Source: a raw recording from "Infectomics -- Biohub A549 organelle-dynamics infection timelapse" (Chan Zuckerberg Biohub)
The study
Live A549 human lung adenocarcinoma cells carrying fluorescent reporters are filmed over time on Mantis, a combined label-free and light-sheet microscope, with Zika virus, with dengue virus or uninfected. For this marker set the record lists dengue (MOI 5, 9 fields, well B4) and uninfected control (9 fields, well C3).

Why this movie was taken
It is one field of a collection made to follow organelles and cell shape during infection; nobody chose it for what it shows. Cells were given dengue virus at MOI 5. Top panel: fluorescence, green = H2B (nucleus), magenta = CAAX (plasma membrane). Bottom panel: label-free phase of the same field, one plane. No channel reports which cells are infected. 44 frames, 27.9 min apart, from 4.5 to 24.5 h after infection (taking the archive's 'hours post perturbation' as the first frame); 0.201 µm per pixel. Fluorescence is a projection that may not span the cells' whole depth, shown at fixed contrast with gamma 0.7; the brightest parts can saturate. Bleaching, drift and focus are not corrected. Fields of one well may overlap, so they are not independent replicates.

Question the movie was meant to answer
Do the nuclei, plasma membranes and overall form of A549 cells change between 4.5 and 24.5 h after dengue virus is added, and if so how and when, compared with uninfected cells?

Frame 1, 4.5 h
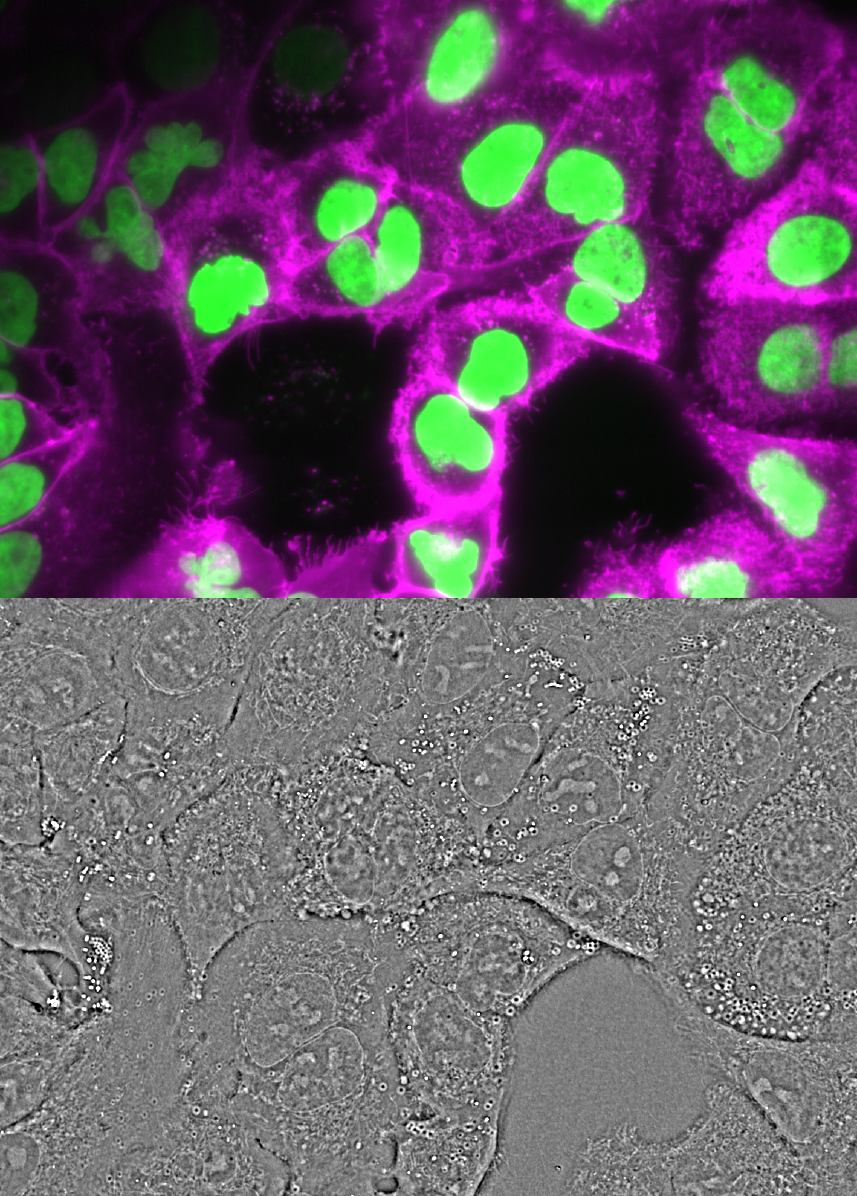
These are A549 cells, a human lung adenocarcinoma line that grows as an adherent epithelial sheet. H2B, a core histone, marks chromatin. CAAX, a lipid-anchored tag, marks the plasma membrane, including its fine protrusions. Dengue is an enveloped RNA virus known from other work to enter by endocytosis and to build its replication sites on ER membranes, so neither marker reports infection directly. The movie instead asks whether infection alters nuclear shape, the cell surface, adhesion or survival downstream. At 4.5 h, viral translation and early RNA synthesis would be expected in infected cells, with little progeny released.

The cells now look spread and viable: phase shows intact nuclear outlines with clear nucleoli, and CAAX shows cell borders and short surface protrusions. No cell is clearly in mitosis or fragmenting. Several nuclei are already lobed or pressed together in pairs, probably reflecting the line's aneuploidy and failed divisions, so such shapes cannot later be credited to dengue by themselves. Refractile granules, possibly lipid droplets or endolysosomes, crowd some cytoplasms. Reporter expression varies widely: one CAAX-dark region holds a spread cell or cells with two adjoining nuclei almost lacking H2B signal, whereas the neighbouring dark region is truly cell-free, leaving space for migration.

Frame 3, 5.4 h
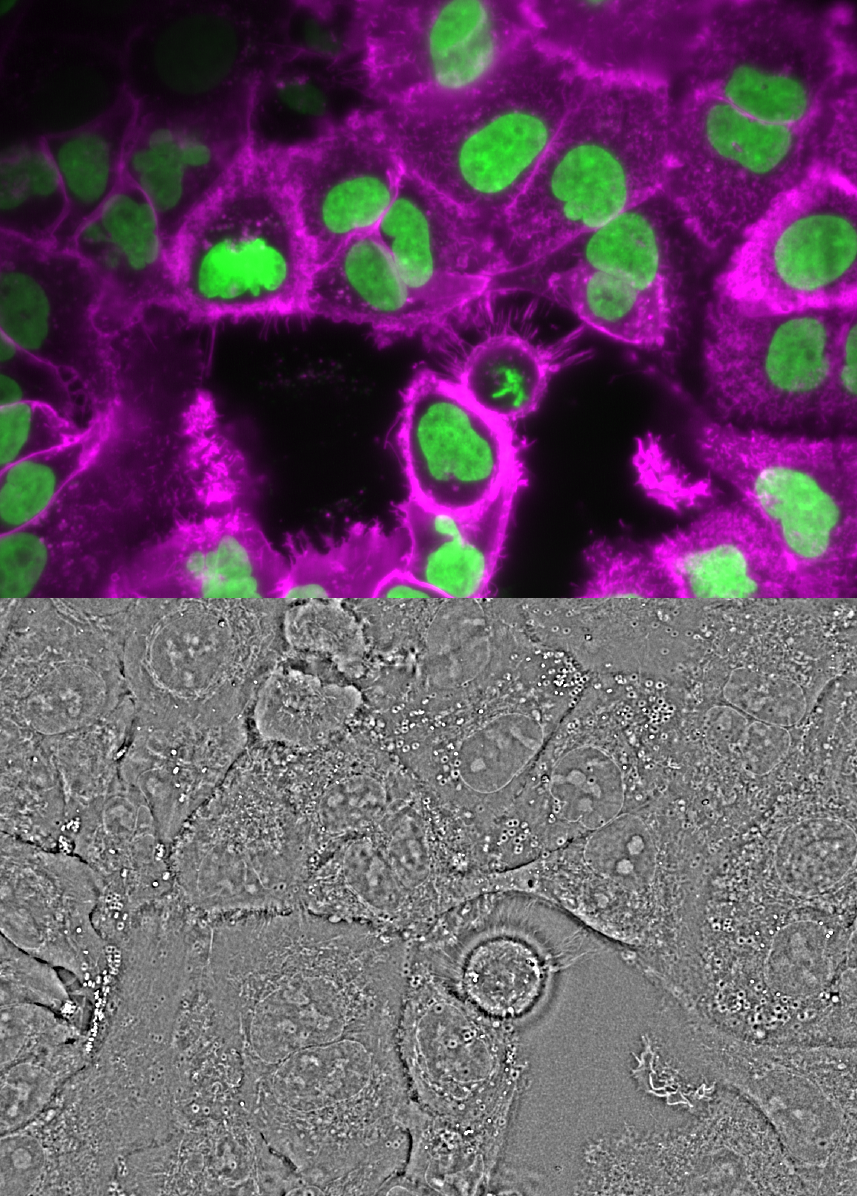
The cells are still cycling at 5.4 h: two enter or complete division, so any infection present has not stopped mitosis in them. The cell bordering the gap was spread at 5.0 h. By 5.4 h it has rounded into a smooth sphere, with its H2B gathered into condensed, branched chromosomes, probably prometaphase. CAAX-marked retraction fibres remain attached where it had spread; these typically guide re-spreading. Smooth rounding with no fragments or blebs argues against apoptosis.

The H2B-poor cell near the upper left had rounded by 5.0 h with clumped chromatin. It is now two adjacent cells in phase, each with a faint H2B mass, so it separated its chromosomes within about 28 min.

A strongly folded CAAX patch, also visible in phase, has appeared at the gap's far edge, probably a ruffling protrusion from the neighbouring cell. Interphase nuclei keep their shapes; their shared H2B dimming is more likely bleaching than histone loss.

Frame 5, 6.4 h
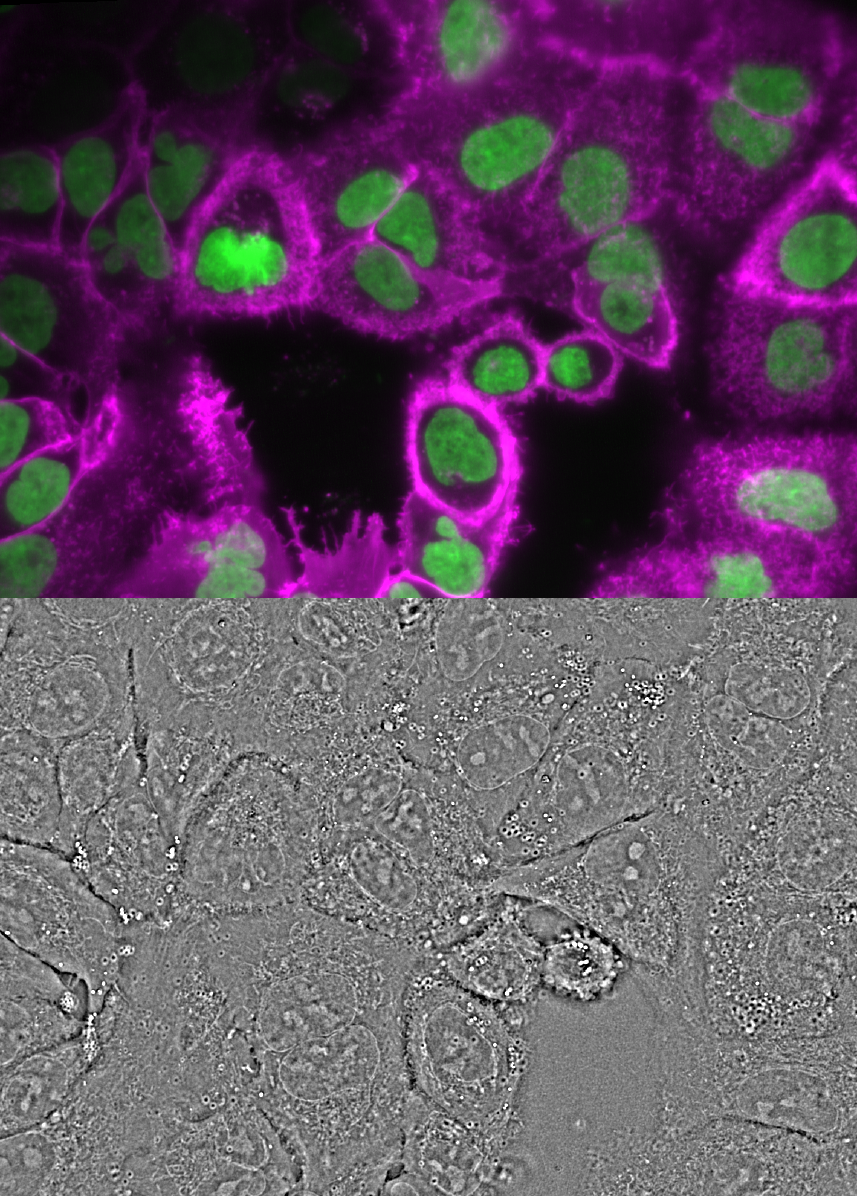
The gap-edge cell completes mitosis within an hour, so the chromosome condensation seen at 5.4 h led to division rather than apoptosis. At 5.9 h, its H2B is packed into a compact, irregular mass while the cell elongates and its surface blebs. The blebs probably reflect cortical contraction around anaphase or cytokinesis, although separated chromosome sets are not resolved. By 6.4 h, CAAX outlines two touching daughters, each with a smooth, less condensed nucleus. The left daughter is already flattening, while the right remains rounder and more refractile. The retraction fibres have largely disappeared, probably absorbed as the daughters re-spread.

The H2B-poor daughters near the upper left are also flattening, and phase now shows their nuclear outlines, so mitotic exit and readhesion still work in both pairs.

The folded CAAX patch vanishes by 5.9 h, consistent with a short-lived ruffle, though a detached membrane remnant is possible. Surrounding interphase nuclei show no shared deformation. These divisions do not establish whether those cells were infected.

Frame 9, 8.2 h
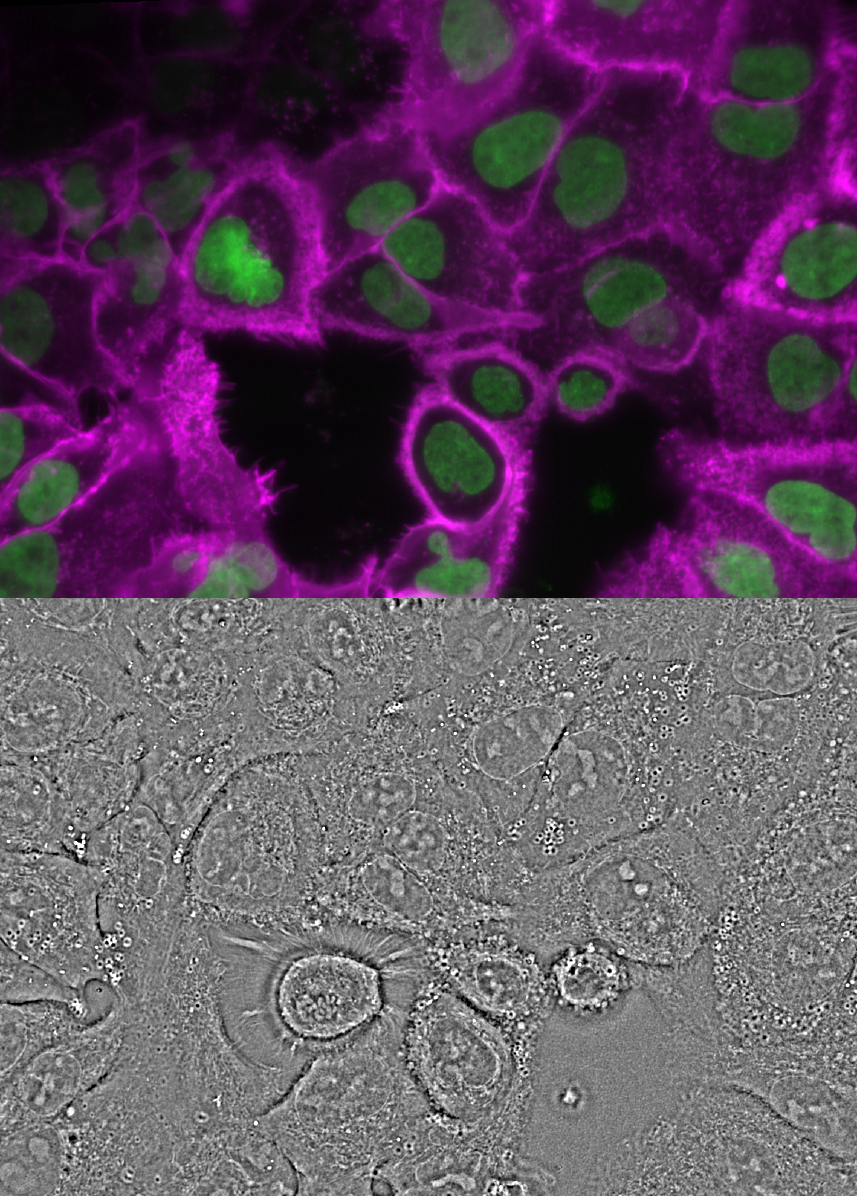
Division continues among the reporter-poor cells, so mitotic entry still works at 8.2 h. In the CAAX-dark area, phase shows a cell that was spread at 7.8 h now rounded into a smooth sphere with radiating retraction fibres. A spread nucleus remains beside it, so the two adjoining nuclei noted earlier probably belonged to separate cells. Its loss of spread area and absence of blebs suggest mitotic rounding, driven by cortical tension and adhesion loss, but its H2B is too faint to confirm chromosome condensation. A second H2B-poor cell near the upper left has divided: its faint H2B forms a narrow metaphase plate at 6.8 h, lies in two separate compact masses by 7.3 h, and the cells are flat again by 7.8 h. Its chromosomes therefore separated within one 28 min interval.

The gap-edge daughters are diverging: one has spread, while its sister stays small, round and refractile about two hours after division. Its smooth H2B-marked nucleus argues against overt apoptosis, so delayed readhesion is likelier.

On the side of the CAAX-dark area away from the gap, a reporter-rich neighbour broadens a filopodia-bearing lamella against cells that carry little reporter, so this is protrusion within a covered area rather than migration into free space. Other nuclei show no common deformation.

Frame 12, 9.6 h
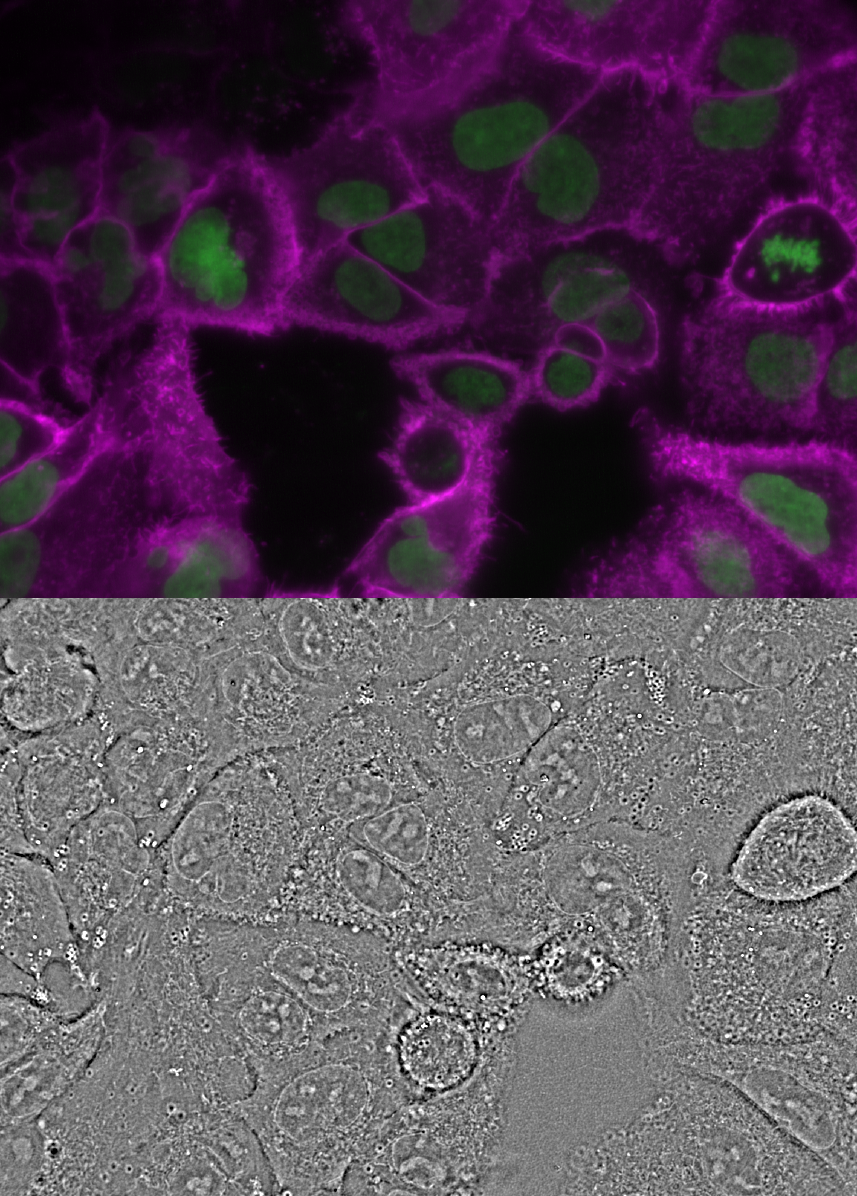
The population is still proliferating at 9.6 h, with divisions overlapping across the field. The rounded CAAX-dark cell did divide: by 8.7 h phase shows two bodies, one already flattening, and both daughters are now spread with distinct nucleoli, so cytokinesis and readhesion took about an hour.

Two more cells have entered mitosis. At the far right, a spread interphase cell rounds between 9.2 and 9.6 h, and its H2B gathers into a ragged plate, consistent with late prometaphase or metaphase. Between the dark areas, another cell's H2B condensed into separate clumps by 9.2 h, then almost vanished while the cell stayed round and intact. Its chromosomes probably moved outside the imaged depth; death is less likely, but its outcome is open.

An H2B-poor cell at the upper left also rounded by 9.2 h. The small refractile daughter remains poorly spread, now beside an H2B-free, CAAX-lined compartment, possibly a bleb or vacuole. No shared cytopathic change is evident.

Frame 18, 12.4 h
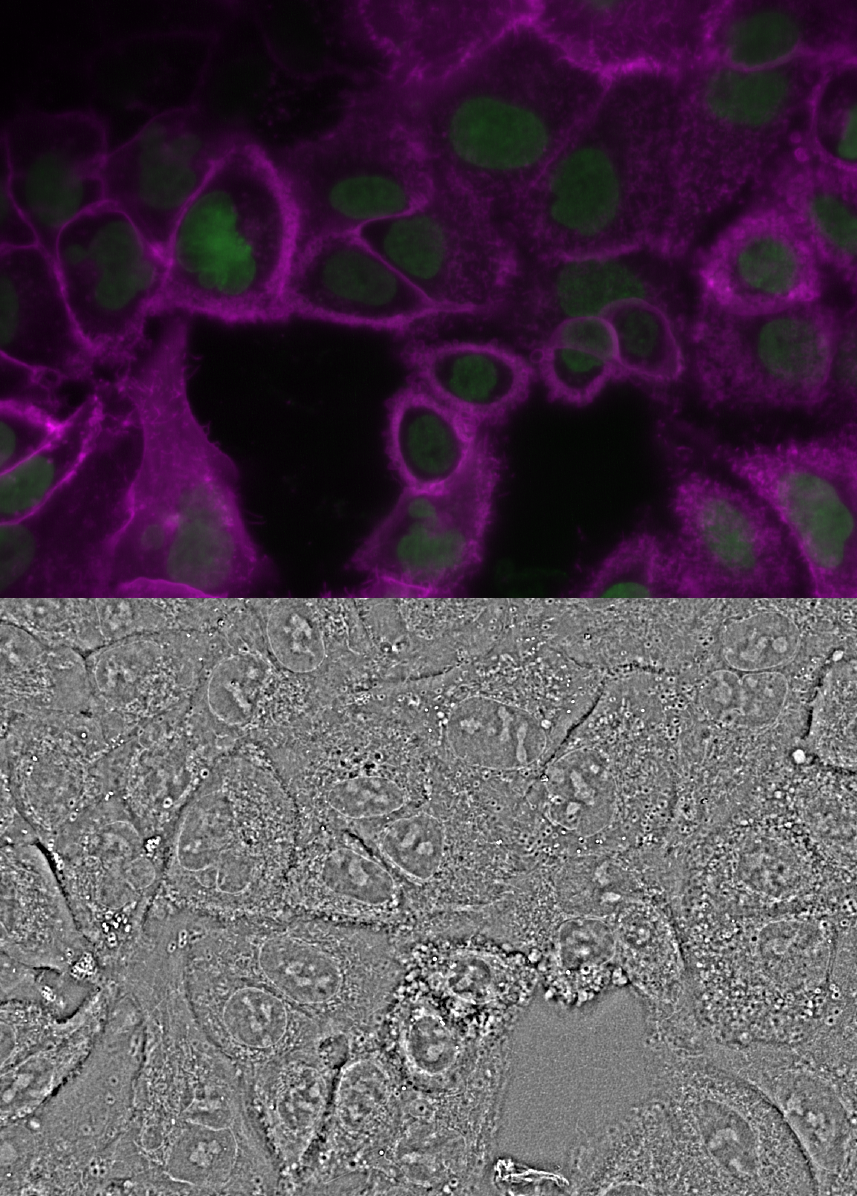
The population continues to divide through 12.4 h. The far-right cell separates its metaphase chromosomes within one interval: by 10.1 h two daughters hold compact H2B masses, and by 10.5 h their nuclei are smooth and the cells are re-spreading. In the CAAX-dark area, another cell rounds by 11.0 h, is two blebbing bodies by 11.5 h, and both daughters are flat by 12.4 h. A cell at the upper right edge has newly rounded, probably for mitosis.

The round cell between the dark areas survived. Its H2B clumps reappear at 10.1 h and become one smooth nucleus by 10.5 h. That nucleus covers about 80 µm², roughly half the area it had before mitosis, and its H2B relative to the neighbouring nucleus has also fallen by more than half. This favours a division whose sister lies outside the imaged depth over exit without division (slippage), which should return all the chromatin to one cell. Incomplete depth coverage leaves some doubt.

The small refractile daughter's nucleus moves through a constriction into the adjoining compartment at 10.1–11.0 h, then straddles both by 12.4 h. That compartment is therefore probably a continuous cytoplasmic lobe, not a vacuole. Other interphase nuclei show no shared cytopathic change.

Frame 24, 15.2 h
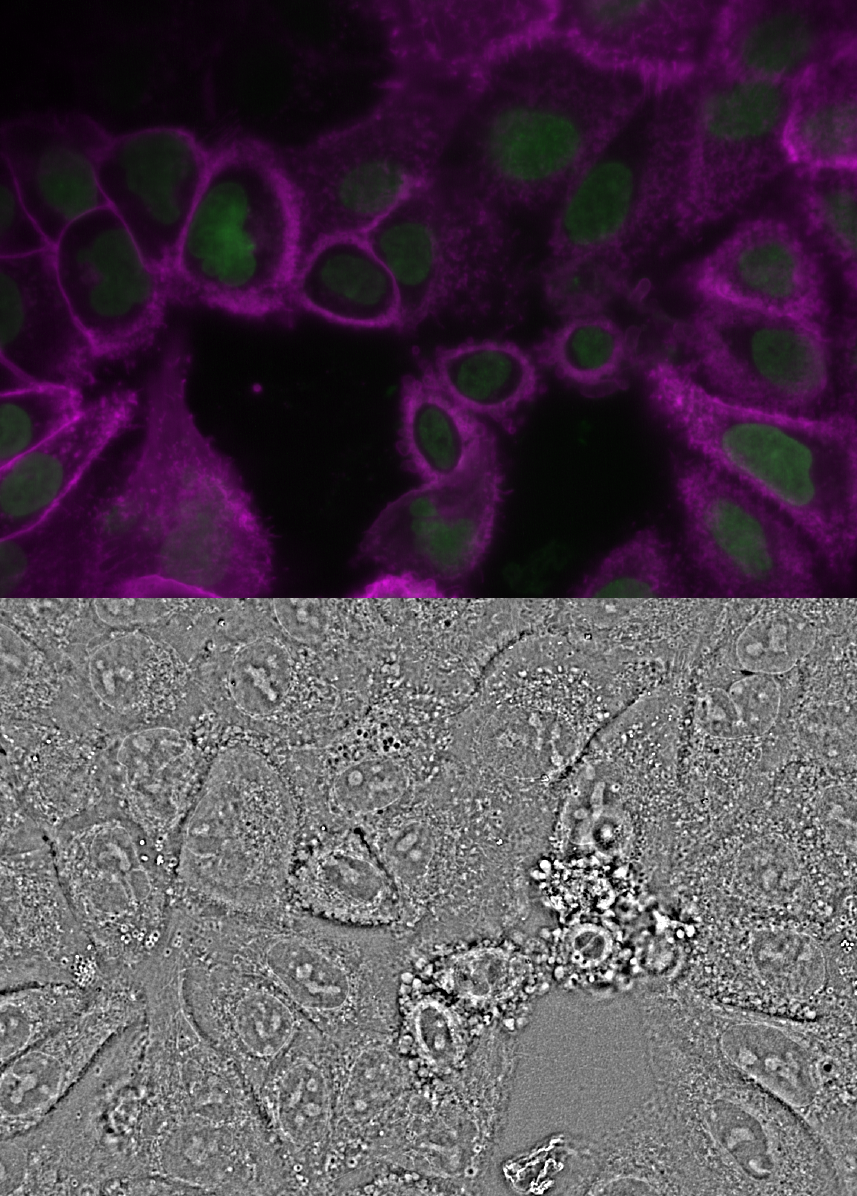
Death appears for the first time beside the small refractile daughter, apparently by apoptosis. A neighbour's broad H2B nucleus is still present at 13.3 h as the cell pulls in. By 13.8 h the nucleus has collapsed to a small remnant and phase shows a mass of blebs. At 14.3–14.7 h, H2B forms bright crescents, consistent with chromatin condensing along the nuclear rim, then it fades by 15.2 h as the blebbing remains persist. Caspase-driven contraction and chromatin condensation would explain this order.

A second cell was probably lost with it. The smaller neighbour, which had its own CAAX outline and a faint H2B nucleus at 12.4 h, shows no separate nucleus from 12.9 h; its outline is gone by 13.8 h, and another refractile mass then lies on the daughter's other side. Overlap with the broad nucleus hides how it ended.

The small daughter survives. Its single nucleus slides back through the constriction by 13.3 h, and the adjoining compartment disappears as the neighbours collapse. This supports a lobe of the daughter, probably tucked under or into the neighbour and withdrawn when that cell died.

A triangular cell left of the death site also retracts and rounds by 13.8 h, but its nucleus stays smooth, so its fate is open. Other cells remain spread. Dengue could cause this early loss, but so could background death.

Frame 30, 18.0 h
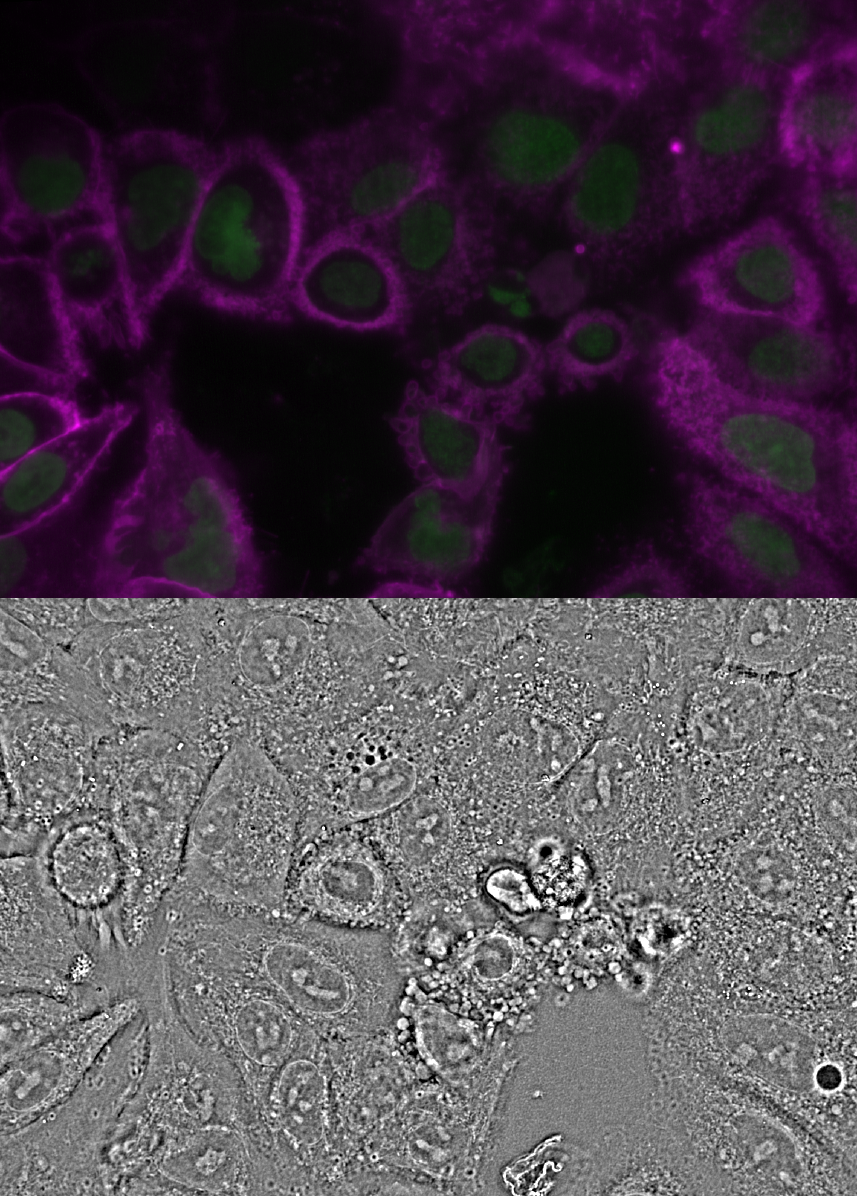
The death site is now breaking down into remnants while a nearby cell recovers and another enters mitosis. The blebbing mass gathers into compact refractile bodies. Condensed H2B lumps reappear in one from 16.1 h, a dim CAAX-marked body sits beside it, and a separate refractile body persists on the other side of the small daughter, all consistent with apoptotic bodies. So the chromatin had not been lost at 15.2 h; it probably lay outside the imaged depth.

The small daughter keeps its smooth nucleus. Of the two contracted cells to its left, the lower one re-spreads from about 17 h, putting out CAAX-lined protrusions as its nucleus broadens, so that contraction was reversible and not early death. No further death is evident.

At the left, a cell with a lobed nucleus is still spread at 17.1 h. Its H2B breaks into clumps by 17.5 h, and by 18.0 h it is a sphere on retraction fibres, probably in prometaphase. Its lobed nucleus therefore did not prevent mitotic entry. Beside the CAAX-dark area, the neighbour's thin extension withdraws by 16.6 h and partly returns by 18.0 h, probably ordinary protrusion turnover. No field-wide dengue effect is apparent.

